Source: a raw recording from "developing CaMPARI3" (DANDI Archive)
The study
CaMPARI is a calcium sensor that violet light converts permanently from green to red while calcium is high. Its fluorescence also dims reversibly on binding calcium. To develop CaMPARI3, the authors expressed CaMPARI1 and candidate variants in mice with viral vectors and compared them by two-photon imaging of living visual cortex.

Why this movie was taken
It is one of many recordings in that comparison. Mouse AAV CaMPARI 1 C5 (P60) received CaMPARI1 by local AAV injection; primary visual cortex, 140 µm deep by the recording's name, 950 nm excitation. Stimuli, and whether this was before or after photoconversion, are not stated. Left: fluorescence; active neurons should darken. Right: same area, dimming below each pixel's 85th percentile in this clip, in noise units, shown white. Movement, bleaching, stray light or vessel shadows can also appear there; faint mottle is noise. No motion or bleaching correction. Raw frames 1-1200 of 9640 (30 Hz), 8 averaged per frame, about 0.27 s apart, 0-39.73 s, smoothed in time and space, so fast events are blurred. Central crop; scale not recorded. The excerpt was placed to include the clearest local dip in the authors' traces, so it is not a random sample.

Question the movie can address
Does fluorescence change during the clip, where and when, and does any change look like cell activity or an artefact?

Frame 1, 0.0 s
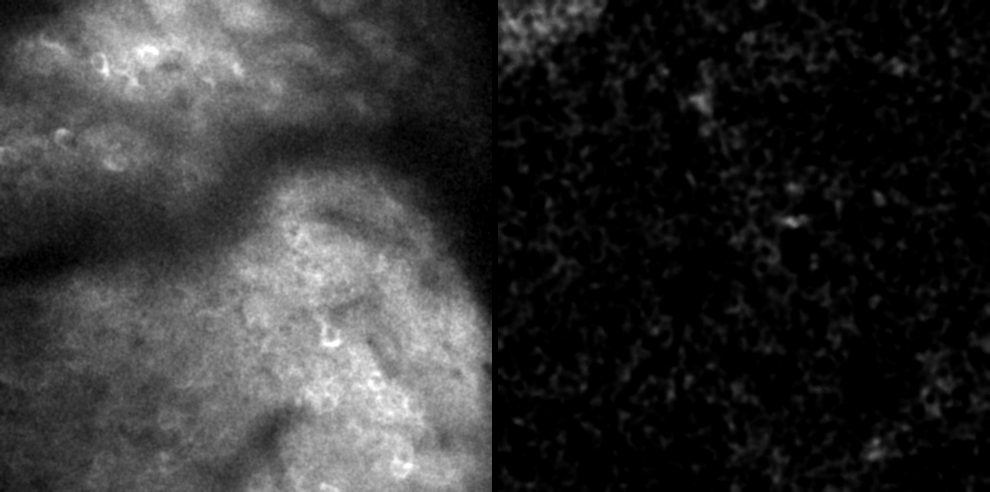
Neurons in the upper layers of the mouse's visual cortex are expressing CaMPARI1, a circularly permuted fluorescent protein fused to calmodulin and its target peptide. When a neuron fires, calcium enters through voltage-gated channels and binds calmodulin, and the sensor dims until pumps and exchangers clear the calcium. Permanent conversion also needs violet light, so two-photon imaging alone should follow only this reversible dimming.

A few cell bodies stand out as bright rings around darker centres, as expected if the sensor fills the cytoplasm but is kept out of the nucleus. The hazy signal between them is probably neuropil, the mesh of dendrites and axons, plus some out-of-focus cells. The broad dark band dividing the tissue, and its smaller branch, are probably shadows of blood vessels nearer the surface, which absorb and scatter light.

Most of the tissue is near its own bright level, so no widespread calcium rise is evident. The dimming map has only a few weak spots, including a small one in the tissue below the vessel shadow, and a diffuse patch at one corner. None clearly outlines a cell body, and one frame cannot separate calcium from movement or noise. A neuronal response should darken a cell or process in place, then recover.

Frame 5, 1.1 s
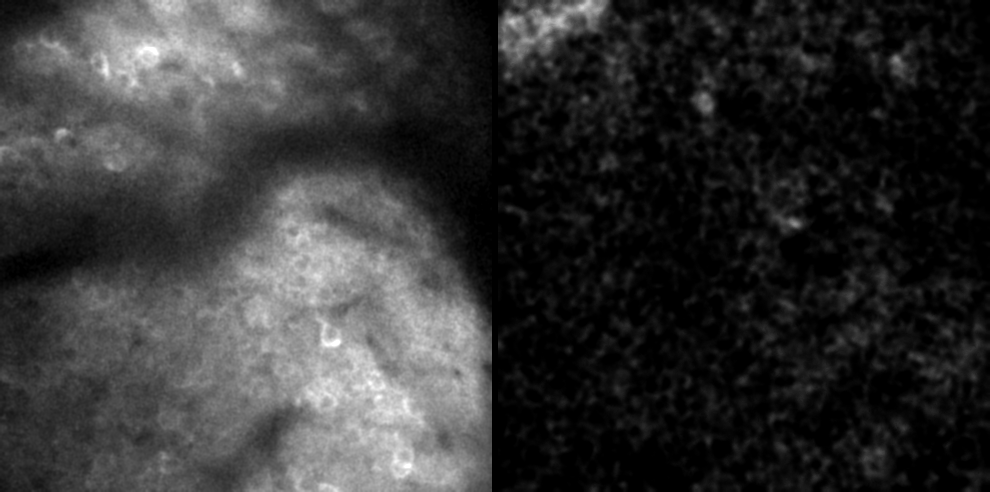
The cortex dims slightly as a whole, and no single neuron stands out, so this is not a convincing neuronal calcium response. The tissue loses roughly 2% of its fluorescence between 0 and 1.1 s. Cell bodies keep their positions, and their rings change no more than the grain of the picture allows, so nothing shows that the cortex moved.

Faint, patchy dimming builds through the bright side of the vessel shadow from about 0.5 s, and the corner patch strengthens steadily. Shared input could raise calcium in many dendrites and axons and dim neuropil this broadly. Swelling vessels nearer the surface could do the same by absorbing more light: in mouse visual cortex, calcium-insensitive GFP also changes with vessel diameter (PMC12119086). The frames cannot separate these. The small spot below the vessel shadow was present from the start and has barely changed, so its onset and recovery remain unseen.

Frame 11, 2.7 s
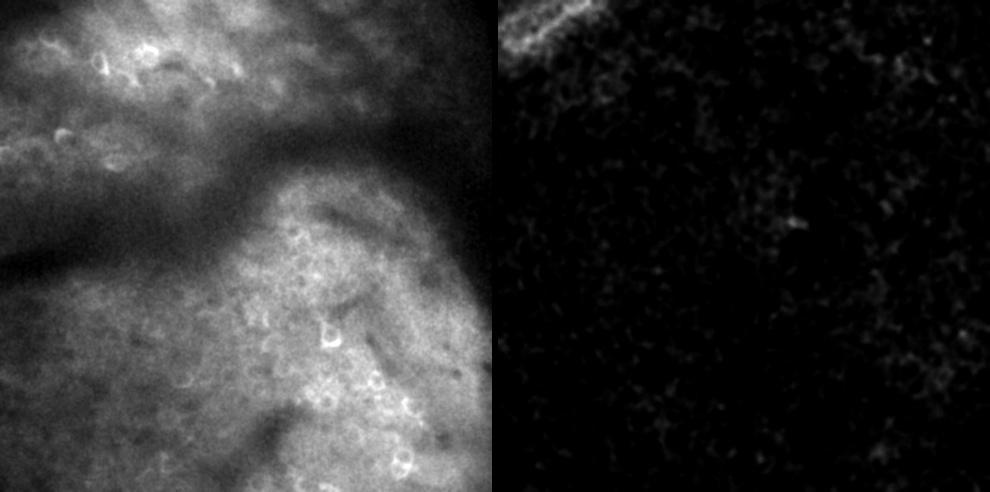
The tissue recovers toward its own bright level together, after a low at about 1.6 s. Neuropil clearing calcium after shared input could brighten this way over about a second, and so could surface vessels narrowing again. The broad dimming fades from most of the field by 2.7 s, on both sides of the vessel shadow. The cells stay in place with stable outlines, so a change of focal depth is not needed to explain the recovery.

The corner patch peaks around 1.6–2.1 s, then narrows to a slanting band along its border. It falls and rises with the rest of the field but by several times more, and it follows no cell, which suits a vascular shadow or another optical effect better than firing.

The small spot below the vessel shadow stays in place as the surrounding dimming fades, so it is local. Faint rings appear briefly near 2 s among cells beyond it, but they are too weak to tell from noise. No neuronal response is convincing yet.

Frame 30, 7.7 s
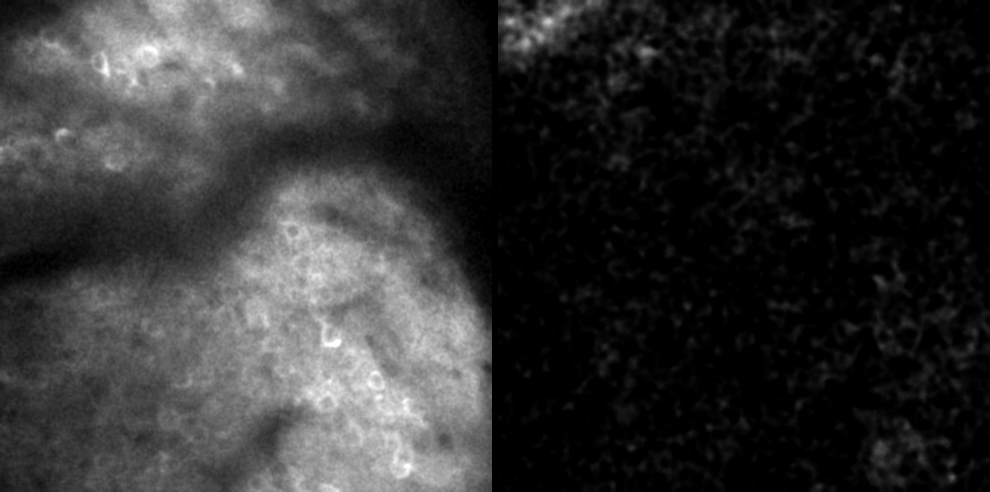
The cortex reaches its brightest level near 4 s and then dims gradually by about 3–4%, and no neuron yet shows a clean calcium response. Patchy dimming returns from about 5.3 s and spreads widely by 6.9–7.7 s, with the corner patch reappearing last. Repeated shared input to neuropil or a slow change in overlying vessels would both fit, because most places dim in proportion while cell outlines stay the same.

The small spot below the vessel shadow outlasts the earlier dimming and has weakened only partly by 7.7 s. It lies at the edge of a ring-shaped cell body. Its very slow brightening is unlike calcium clearance after a burst and suggests that this edge is creeping into focus, so a small local drift is plausible there.

A new patch starts around 5.3 s at the bright ring-shaped cell beyond the smaller vessel branch. That cell loses no more light than the neuropil around it, so the patch is part of the broad dimming rather than firing of that neuron.

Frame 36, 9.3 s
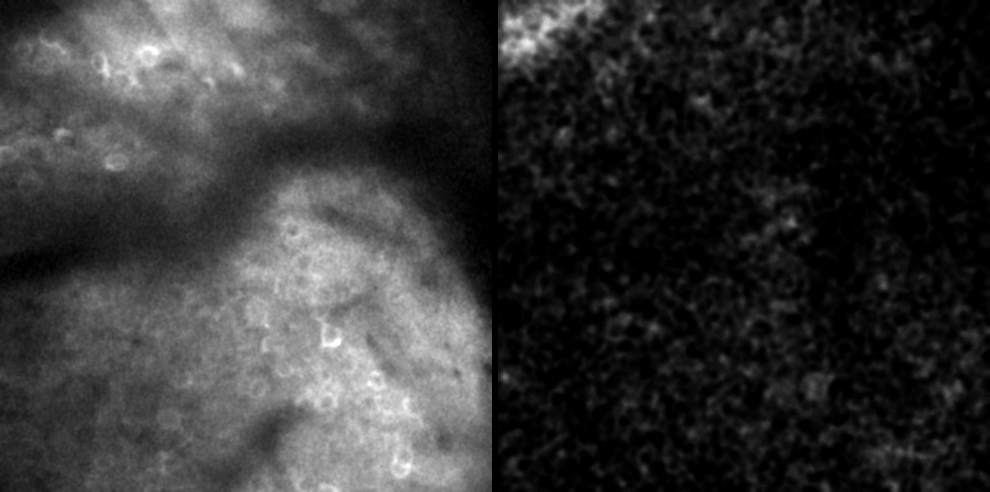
The cortex begins a sharper, shared dimming, and a few small places fall faster than the tissue around them. Tissue brightness holds steady from about 8.0 to 8.8 s and then drops on both sides of the main vessel shadow. Synchronous input to neuropil could do this, as could vessel dilation shading the tissue.

Below the shadow, a faint ring-shaped cell that was clear at 3–5 s starts to darken from about 8.7 s, ahead of its surroundings. A small curved cell across the shadow has also begun to dim by 8.5 s. Calcium entering these neurons would dim them in place; it is too early to see recovery.

Dimming around the ring-shaped cell beyond the smaller vessel branch weakens to about 8.5 s and then merges with the general fall. That neuron never dimmed more than its neighbourhood, so it remains a poor candidate. Neighbouring cells keep their positions and outlines, which argues against a jump in focus. The corner patch strengthens by 8.3 s and stays, independent of any cell.

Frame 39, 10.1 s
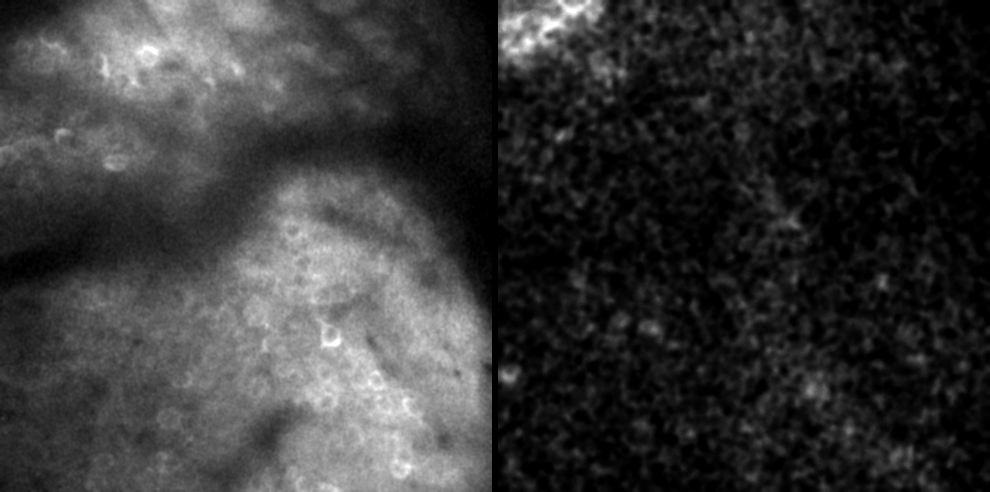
Two or three small places in the cortex dim well beyond the tissue around them, and one is a recognisable neuron, so these are the first plausible calcium responses. In the dimmer tissue below the main vessel shadow, two neighbouring spots strengthen in place from 9.3 to 10.1 s, and another is strong at the field's edge by 9.9 s. The spot nearer the bright tissue lies on the faint ring-shaped cell that was visible earlier: its cytoplasmic rim sinks into the neuropil while a dark gap beside it, probably a small vessel, stays unchanged. Calcium binding CaMPARI1 throughout a soma would do this, whereas a depth shift large enough to erase the cell should also alter its neighbours.

The whole field reaches a low near 10 s, so the cells respond within a shared event. The streak beside the ring-shaped cell just beyond the shadow does not fill that soma, which weakens the case for firing there. The corner patch intensifies, still unrelated to any cell. Recovery is not yet seen.

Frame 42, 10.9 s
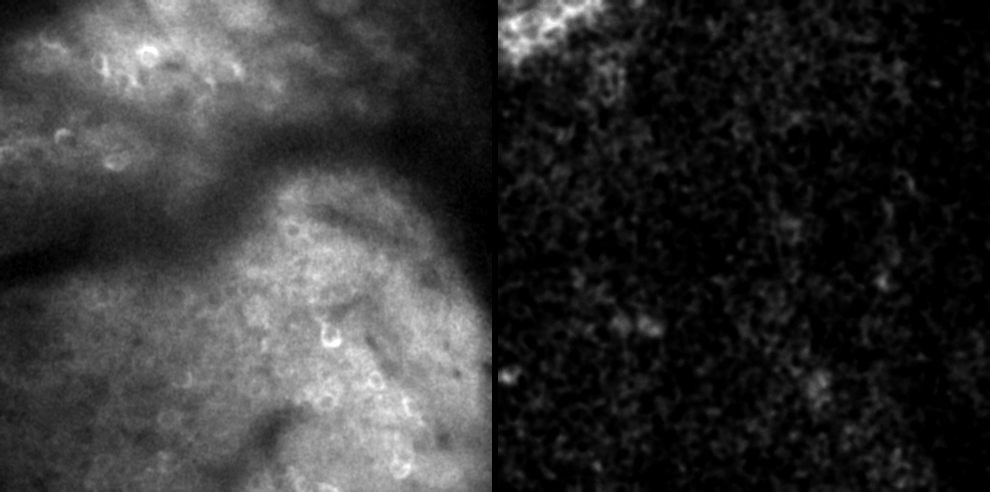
Background dimming begins to ease across the tissue by 10.9 s, but a few small places stay dim, so those changes are truly local. In the dimmer tissue below the shadow, the neighbouring pair and the spot at the field's edge hold their positions with little change. One member of the pair covers the ring-shaped cell seen earlier, whose rim is still lost in the neuropil. Sustained calcium, with CaMPARI1 releasing it slowly, could keep that soma dim this long. In cultured neurons CaMPARI1 does unbind calcium more slowly than its successor (PMC6202339).

The other member and the edge spot are less clear, because their cells are faint or cut off by the border. None of the three has recovered, so the responses remain incomplete. Nearby cells and small dark gaps keep their shapes, so slipping out of focus is the weaker explanation.

The streak beside the cell just beyond the shadow softens into a diffuse patch, further weakening the case for firing there. Across the shadow, dimming at the small curved cell persists. The corner patch stays strong.

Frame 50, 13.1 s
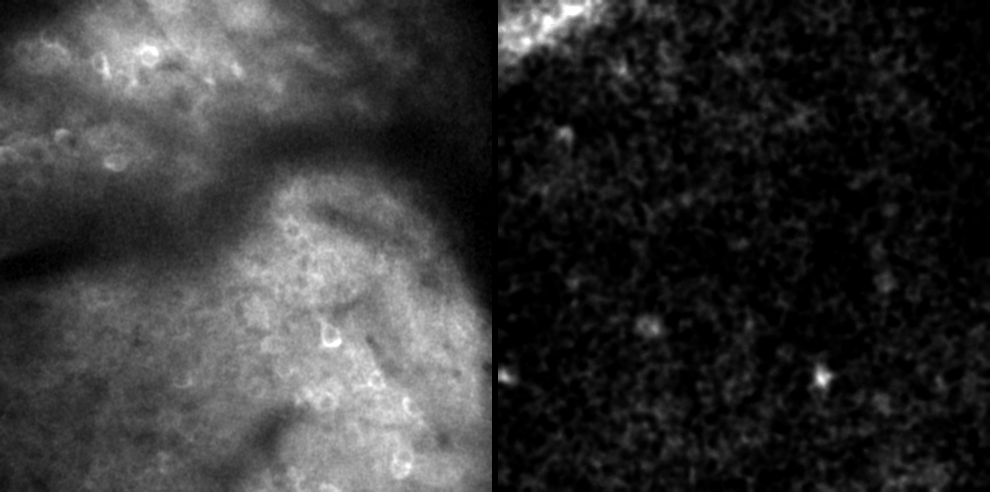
A small neuron now gives the most compact and strongest local dimming so far, a good candidate for a calcium response. Just beyond the bright cup-shaped cell, toward the rings near the smaller vessel branch, a diffuse patch condenses by 11.7 s, strengthens to about 12.8 s and remains at 13.1 s. It covers a faint ring-shaped cell with a dark centre, about the size of neighbouring somata. The rim falls about 8% relative to the surrounding neuropil while the dark nucleus stays in place. Calcium rising in the cytoplasm of one cell would do this.

A bright structure leaving the focal plane is the alternative, but the tissue just around the cell keeps the same fine pattern through the dip, and the cup-shaped neuron does not dim. Recovery has not been seen.

Below the shadow, the pair merges into a streak, then leaves one rounded spot on its ring-shaped cell; the edge spot weakens a little and returns. Across the shadow, dimming at a small curved cell becomes an arc. These cells stay dim together, which suits shared drive.

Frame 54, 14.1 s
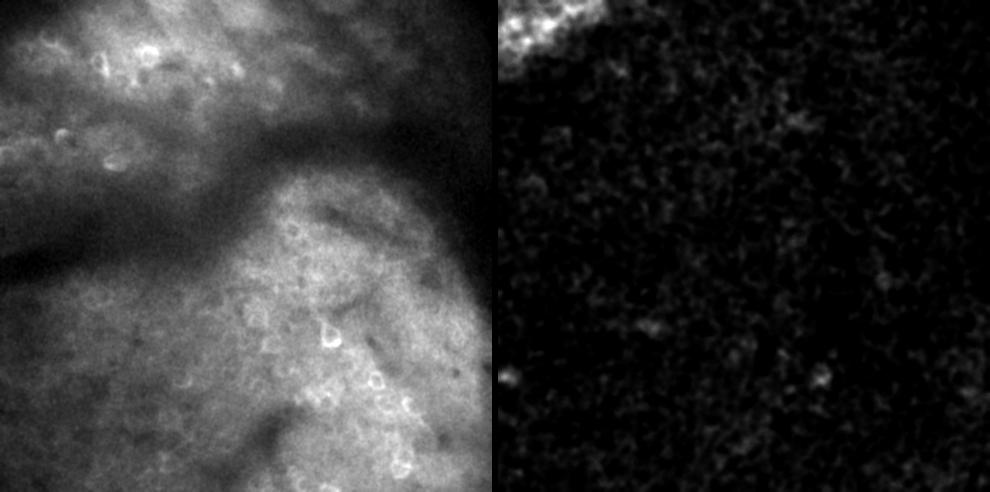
The strongest local dimming is now recovering in place, which makes a calcium response in that small neuron more plausible. Just beyond the cup-shaped cell, the spot is deepest around 12.8 s, holds until about 13.1 s, then weakens steadily to 14.1 s, with about half of its local dip regained. Pumps and exchangers clearing calcium from the soma, followed by release from the sensor, could restore brightness over a few seconds. As it weakens, the dimming looks patchy and slightly hollow, as expected if the cytoplasm dims around a nucleus, though it is close to noise.

The rounded spot on the ring-shaped cell below the main shadow flattens, the arc at the small curved cell fades, and the background dimming eases. Shared recovery fits an event that engaged several cells and the neuropil together. Cell outlines and dark gaps stay the same as far as the noise allows, so the frames do not show a change of focus.

The edge spot and corner patch persist.

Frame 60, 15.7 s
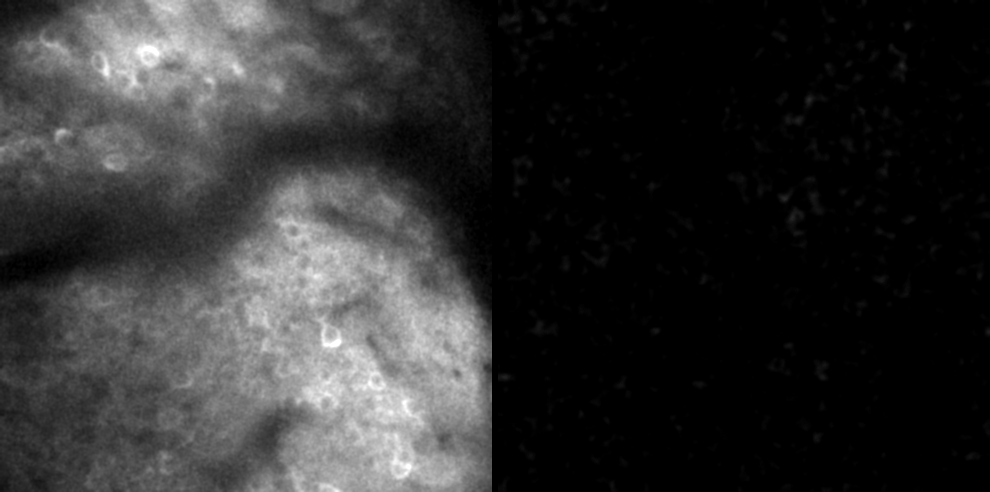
The cortex returns almost entirely to its own bright level, and the candidate neurons recover with it, as expected if a shared bout of activity is ending. The spot beyond the cup-shaped cell keeps weakening and is nearly gone by about 15.2 s, completing a local dip about three seconds wide at half its depth. Below the main shadow, the ring-shaped cell of the pair regains much of its rim by 15.7 s, and the edge spot fades over the same period. Slow calcium clearance in these somata fits both the speed and the return of each cell in its old place.

The corner patch, which never followed any cell, also fades by 15.7 s. Its timing shows that something optical or vascular changes alongside the cells, so the shared part of the dimming cannot all be assigned to calcium. A common cause such as a burst of cortical activity could raise calcium in neurons and also widen vessels. Focal drift is less likely, because the tissue around the cells keeps the same fine pattern before, during and after the dip.

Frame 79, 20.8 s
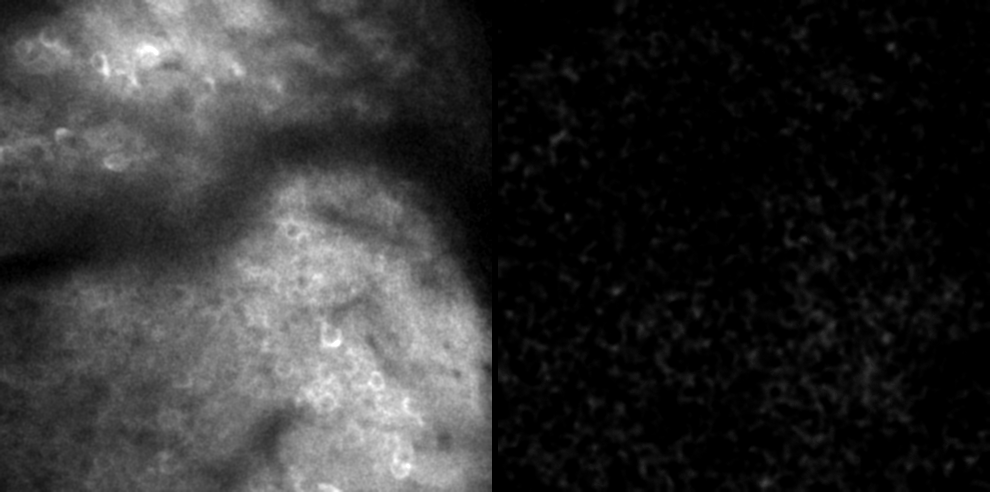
The cup-shaped neuron beyond the main vessel shadow now gives the clip's cleanest single-cell dimming, the strongest candidate yet for a calcium response. It darkens from about 16.0 s, is lowest at 16.8–17.1 s at about 6% below the neighbouring tissue, and is nearly back by 18.7 s. A burst of firing could do this: calcium dims cytoplasmic CaMPARI1, then clearance restores it over a second or two. Most of the tissue is near its own bright level, and other ring-shaped cells do not dip with it.

The cell dims by a similar fraction around its rim, at its centre and at the pointed process, without changing place or shape. Its lower rim is so bright that it saturates the picture, so a dimmer ring looks like an open cup; the opening is therefore not evidence of movement. One event in one cell still falls short of proof.

From about 20.4 s, weak mottled dimming spreads through tissue on both sides of the shadow, and the ring-shaped cell below it darkens again.

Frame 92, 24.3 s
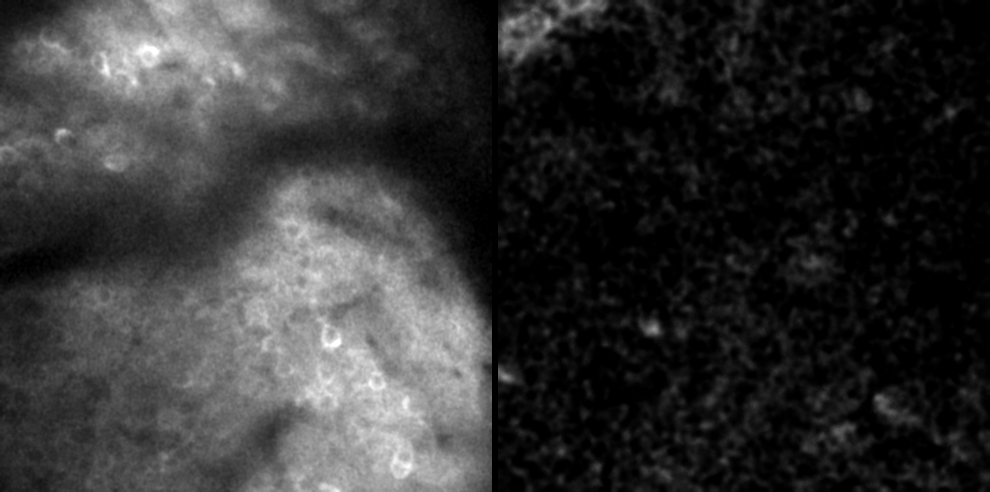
The same places in the cortex dim together again, which suggests that the same neurons are being driven repeatedly. The ring-shaped cell below the main shadow began to fall at about 20.4 s, nearly 12 s after its first fall near 8.7 s. It condenses into a compact spot by 23.7 s and persists at 24.3 s, and its rim again vanishes into the neuropil. The other member of the pair and the spot at the field's edge are dim by 23.2 s. Recurrent calcium responses in a few cells fit this well.

The corner patch also returns from 22.4 s. It contains no cell, so calcium there does not explain it, but vessels dilating when cortex becomes active could: gratings alone reduce the fluorescence of calcium-insensitive GFP in mouse visual cortex (PMC12119086). Tissue revisiting an earlier depth would also repeat, yet the fine pattern around the ring-shaped cell is the same whether that cell is bright or dim.

A curved patch beside the rings near the smaller branch grows from about 21.9 s, but it follows no clear soma and has not recovered.

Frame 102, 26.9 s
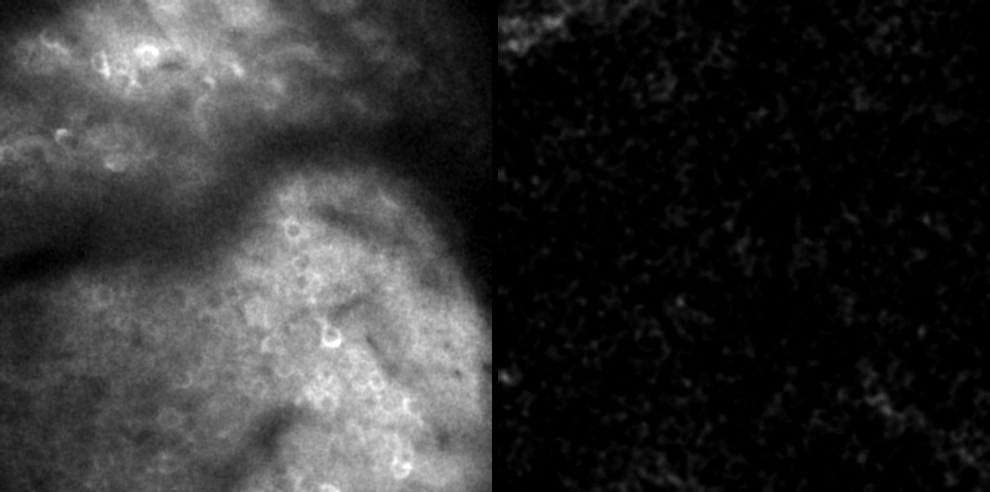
Dimming fades across most of the cortex by 26.9 s, ending a second shared episode much like the one before 15.7 s. The weak background dimming is strongest around 24.8–25.1 s. The ring-shaped cell below the main shadow regains its rim around 26.1 s and the edge spot weakens later, while the cell-free corner patch shrinks by 26.9 s. Neurons clearing calcium and vessels narrowing after shared activity could both contribute, and the cell-sized parts are better explained by calcium because the tissue around them keeps its pattern.

The small neuron beyond the cup-shaped cell, which dimmed strongly near 12.8 s, stays bright this time. A cell that responds in one episode and not the next is normal for selective cortical neurons, though a single response could also be spontaneous.

The curved patch beside the rings near the smaller vessel branch condenses around 25.1–25.6 s, then weakens to a faint streak. A dendrite or group of neurites could admit and clear calcium over several seconds, but the patch changes shape and never fills a recognisable soma.

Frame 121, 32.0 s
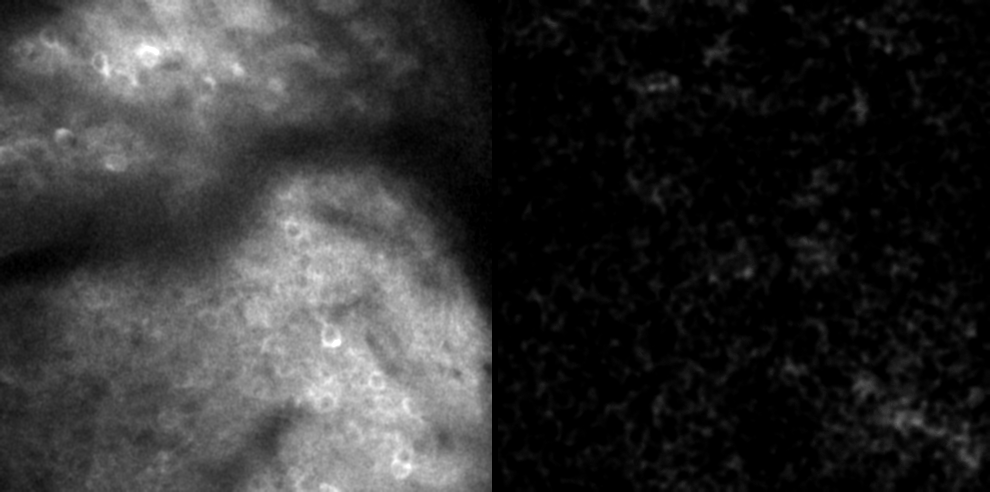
The cortex is mostly quiet between shared episodes, and no neuron shows a clean calcium response here. Most tissue stays near its own bright level until about 31.2 s, then weak mottled dimming spreads by 32.0 s. The ring-shaped cell below the main shadow is clear again through 29–31 s, so its earlier losses were reversible.

A slanting band near the rings by the smaller vessel branch, faint at 26.9 s, nearly recovers by 30.9 s and then strengthens by 32.0 s as the field dims. Calcium in dendrites and axons could dim neuropil this way, but the band fills no soma and runs past a small dark gap, so shifting tissue or a changing vessel shadow is also possible. A fainter patch gathers between the cup-shaped neuron and the main shadow from about 28.8 s and stays, also without outlining a cell; it is close to where cell edges have been changing slowly since the start.

The corner patch returns briefly around 29–30 s without the pair or edge spot, so it can change independently of the neurons.

